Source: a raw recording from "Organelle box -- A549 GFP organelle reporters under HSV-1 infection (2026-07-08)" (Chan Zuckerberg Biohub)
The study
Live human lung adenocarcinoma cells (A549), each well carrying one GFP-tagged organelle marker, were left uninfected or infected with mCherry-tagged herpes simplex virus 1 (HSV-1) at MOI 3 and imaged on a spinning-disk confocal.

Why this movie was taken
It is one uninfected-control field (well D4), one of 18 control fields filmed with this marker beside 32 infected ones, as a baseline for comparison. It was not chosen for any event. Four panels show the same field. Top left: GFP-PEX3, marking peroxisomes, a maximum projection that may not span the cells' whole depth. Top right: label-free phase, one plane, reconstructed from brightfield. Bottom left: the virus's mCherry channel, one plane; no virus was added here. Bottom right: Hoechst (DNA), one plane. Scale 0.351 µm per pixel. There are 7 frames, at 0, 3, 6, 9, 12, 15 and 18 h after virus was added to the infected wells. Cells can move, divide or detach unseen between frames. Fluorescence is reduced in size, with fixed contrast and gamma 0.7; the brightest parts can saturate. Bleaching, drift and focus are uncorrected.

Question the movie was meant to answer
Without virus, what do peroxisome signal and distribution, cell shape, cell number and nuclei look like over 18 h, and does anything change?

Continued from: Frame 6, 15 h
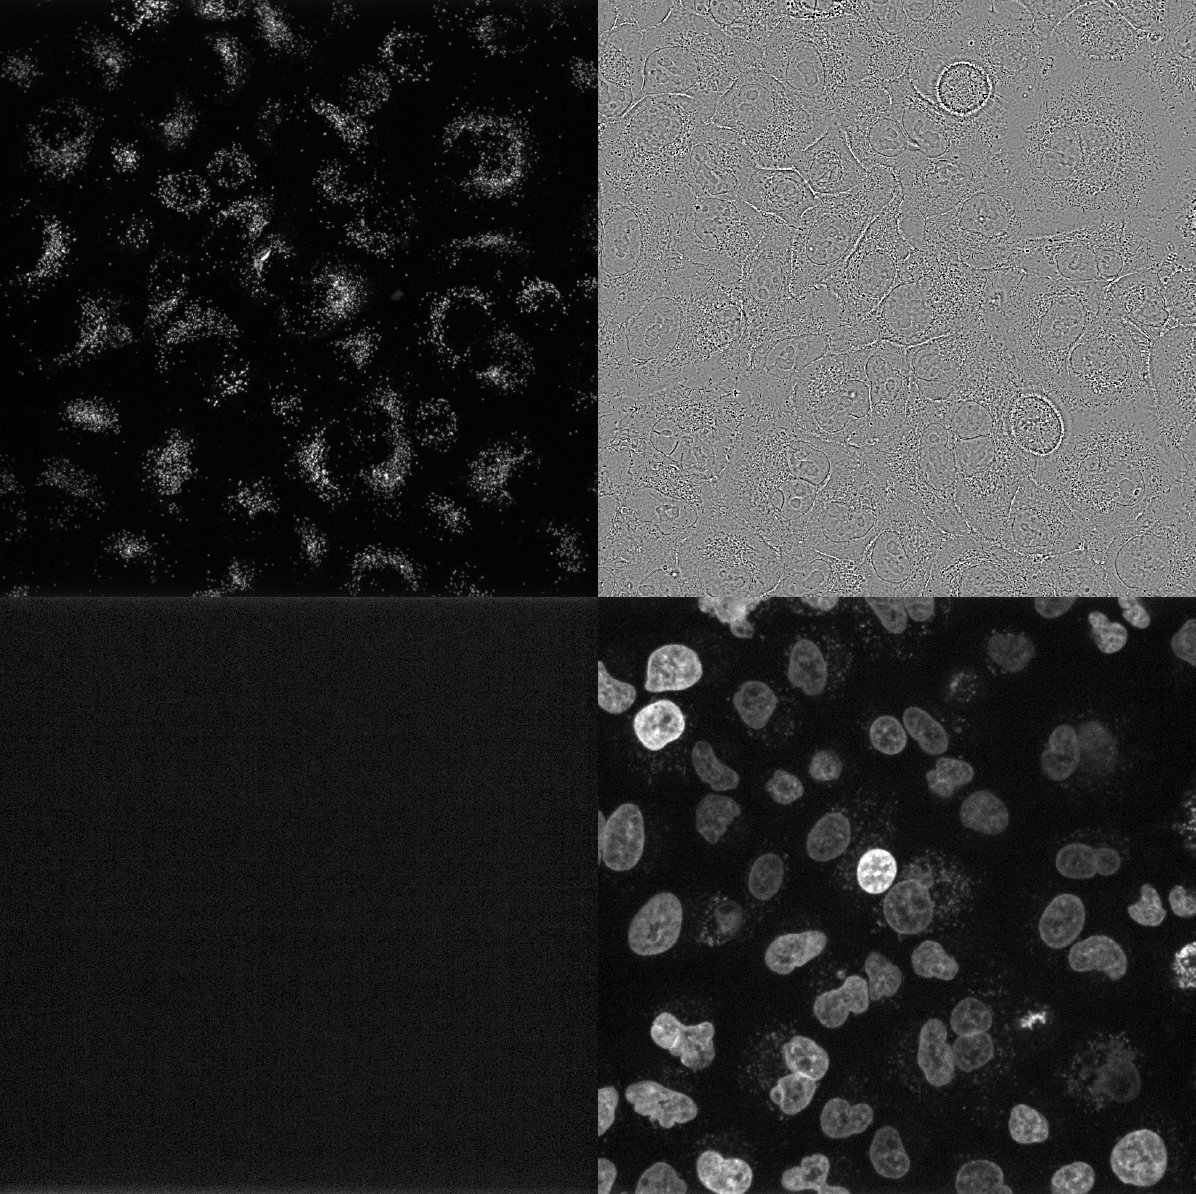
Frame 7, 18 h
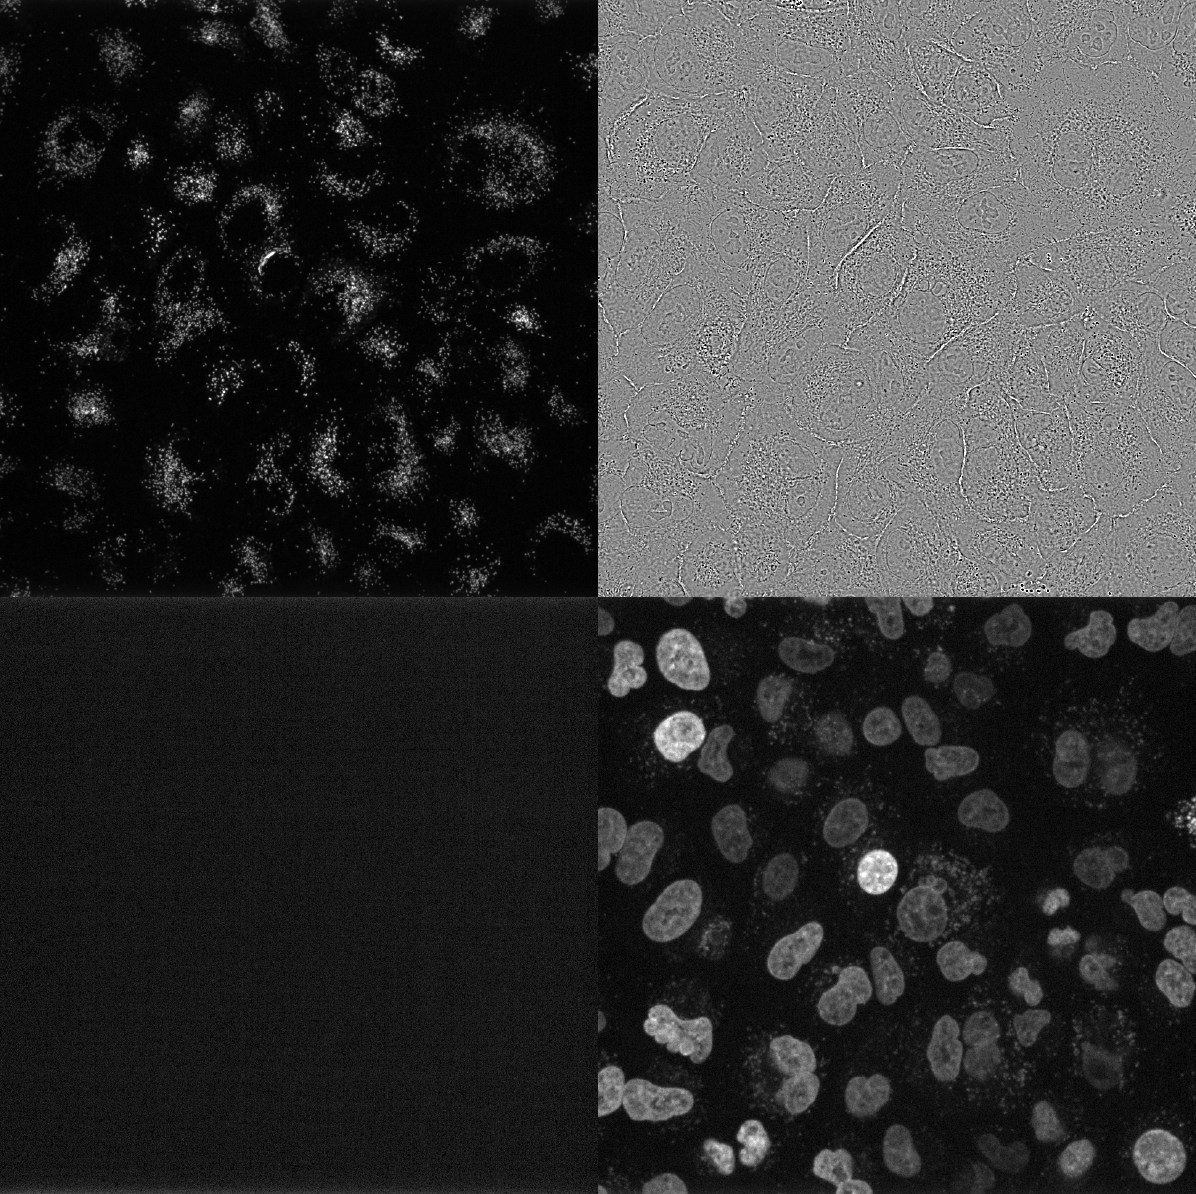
The uninfected sheet completed several divisions, leaving no clearly rounded mitotic cells. Where the lower-right cell had condensed chromosomes, two small, irregular nuclei now lie in flattened cells, so it probably exited mitosis and respread within 3 h. The condensed chromosomes at the right edge and the rounded cell near the top have likewise each given way to two nuclei in spread cells, supporting my mitotic reading. Right of centre and at the lower left, two more single nuclei are each replaced by compact pairs, probably early-G1 daughters. Their peroxisomes form smaller, dispersed groups, consistent with partitioning.

The presumed dying cell has shrunk again, with dimmer, patchy Hoechst and its least GFP-PEX3 yet, so slow breakdown is once more likelier than recovery. The petal-like and binucleate cells persist.

Against the Hoechst-bright nucleus, a GFP-PEX3 streak about 5 µm long has lengthened to a 7–10 µm arc along the nuclear margin, perhaps a tubulated peroxisome or a tight row. Elsewhere peroxisomes remain punctate. Over 18 h uninfected cells divide, close gaps and redistribute peroxisomes. Resolved puncta per nucleus fell from about 44 to 36, almost all of it since 12 h, as divisions outpaced the field-wide rise in puncta. Crowding and dimming may exaggerate that fall. The virus channel stays at background.

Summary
In these uninfected A549 cells, GFP-PEX3 sits in the membranes of individual peroxisomes, which work in lipid breakdown and peroxide handling. The cells inherit peroxisomes at division and probably position them along microtubules. At 0 h a spread sheet left about 14% of the field uncovered. Cells advanced from both flanks, halving that area by 3 h and nearly closing it by 9 h; by 15 h the sheet was continuous.

Meanwhile single nuclei were repeatedly replaced by smaller pairs with separate, sometimes unequal, peroxisome groups, probably after unseen divisions. At 15 h one rounded cell held condensed chromosomes and scattered peroxisomes. By 18 h two small nuclei lay there in flattened cells, so its remaining mitosis and respreading took under 3 h. One pair lost the border between its cells at 6–9 h and then shared one peroxisome territory.

Peroxisomes shifted between compact masses, crescents and rings but stayed mostly punctate. One small cell lost most of its GFP-PEX3 by 9 h and shrank, so it was probably dying slowly, while lobed and paired nuclei persisted in attached cells.

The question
Mostly. Nuclear profiles rose from about 40 at 0 h to about 50 at 12 h and nearly 70 at 18 h, through probable division plus some immigration. The cells became more crowded, and median nuclear area fell from about 230 to 185 µm². Most nuclei stayed intact, though many were irregular from the start. Total GFP-PEX3 signal stayed nearly constant and resolved puncta rose about 50%, less than the nuclei. Puncta per nucleus therefore held at about 44–47 to 12 h, then fell to about 36 at 18 h; GFP per nucleus fell about 40%. A second field of this well showed the same late fall, but a sparser field in another well kept its puncta per nucleus. Dilution by division fits, but bleaching, projection depth and unresolved crowded puncta could contribute, so absolute organelle number is not known. The virus channel stayed at background, whereas it brightened strongly in an infected field. The 3 h gaps leave most divisions inferred.

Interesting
1. Paired nuclei share one peroxisome territory. In one pair a clear border at 6 h vanished by 9 h, which points to failed cytokinesis. The large upper-right pair lasted from 0 to 18 h without visible division, perhaps a tetraploid arrest: in A549 cells cytokinesis failure can activate p53 and p21 (PMC5287111), although primary fibroblasts showed no such checkpoint (PMC554097). Binucleation is likely and arrest speculative. A membrane label, p21 staining and faster imaging would test both.

2. Several cells carry Hoechst puncta outside the nucleus. They already surround the large central cell's nucleus at 0–3 h, and the number detected rose several-fold over 18 h here and in two other control fields. A dim lower-right nucleus, deeply lobed at 0–9 h, looks smoother later as puncta appear around it, so lobing may be reversible, or the focal plane changed. The puncta could be lysosomal dye, mitochondrial DNA or cytosolic DNA. I am confident they exist but not what they are. LysoTracker, TFAM and cGAS labelling, plus a Hoechst-free control, would separate these.

3. A GFP-PEX3 streak at the persistently Hoechst-bright nucleus lengthened from about 5 to 7–10 µm at 15–18 h. It follows the nuclear margin, while the nearest cell-edge ridge in phase lies 4–5 µm away, so it is not simply squeezed along that edge. It could be an elongated peroxisome or a row lining the nucleus. Confidence is low; catalase or PMP70 staining with super-resolution would tell.

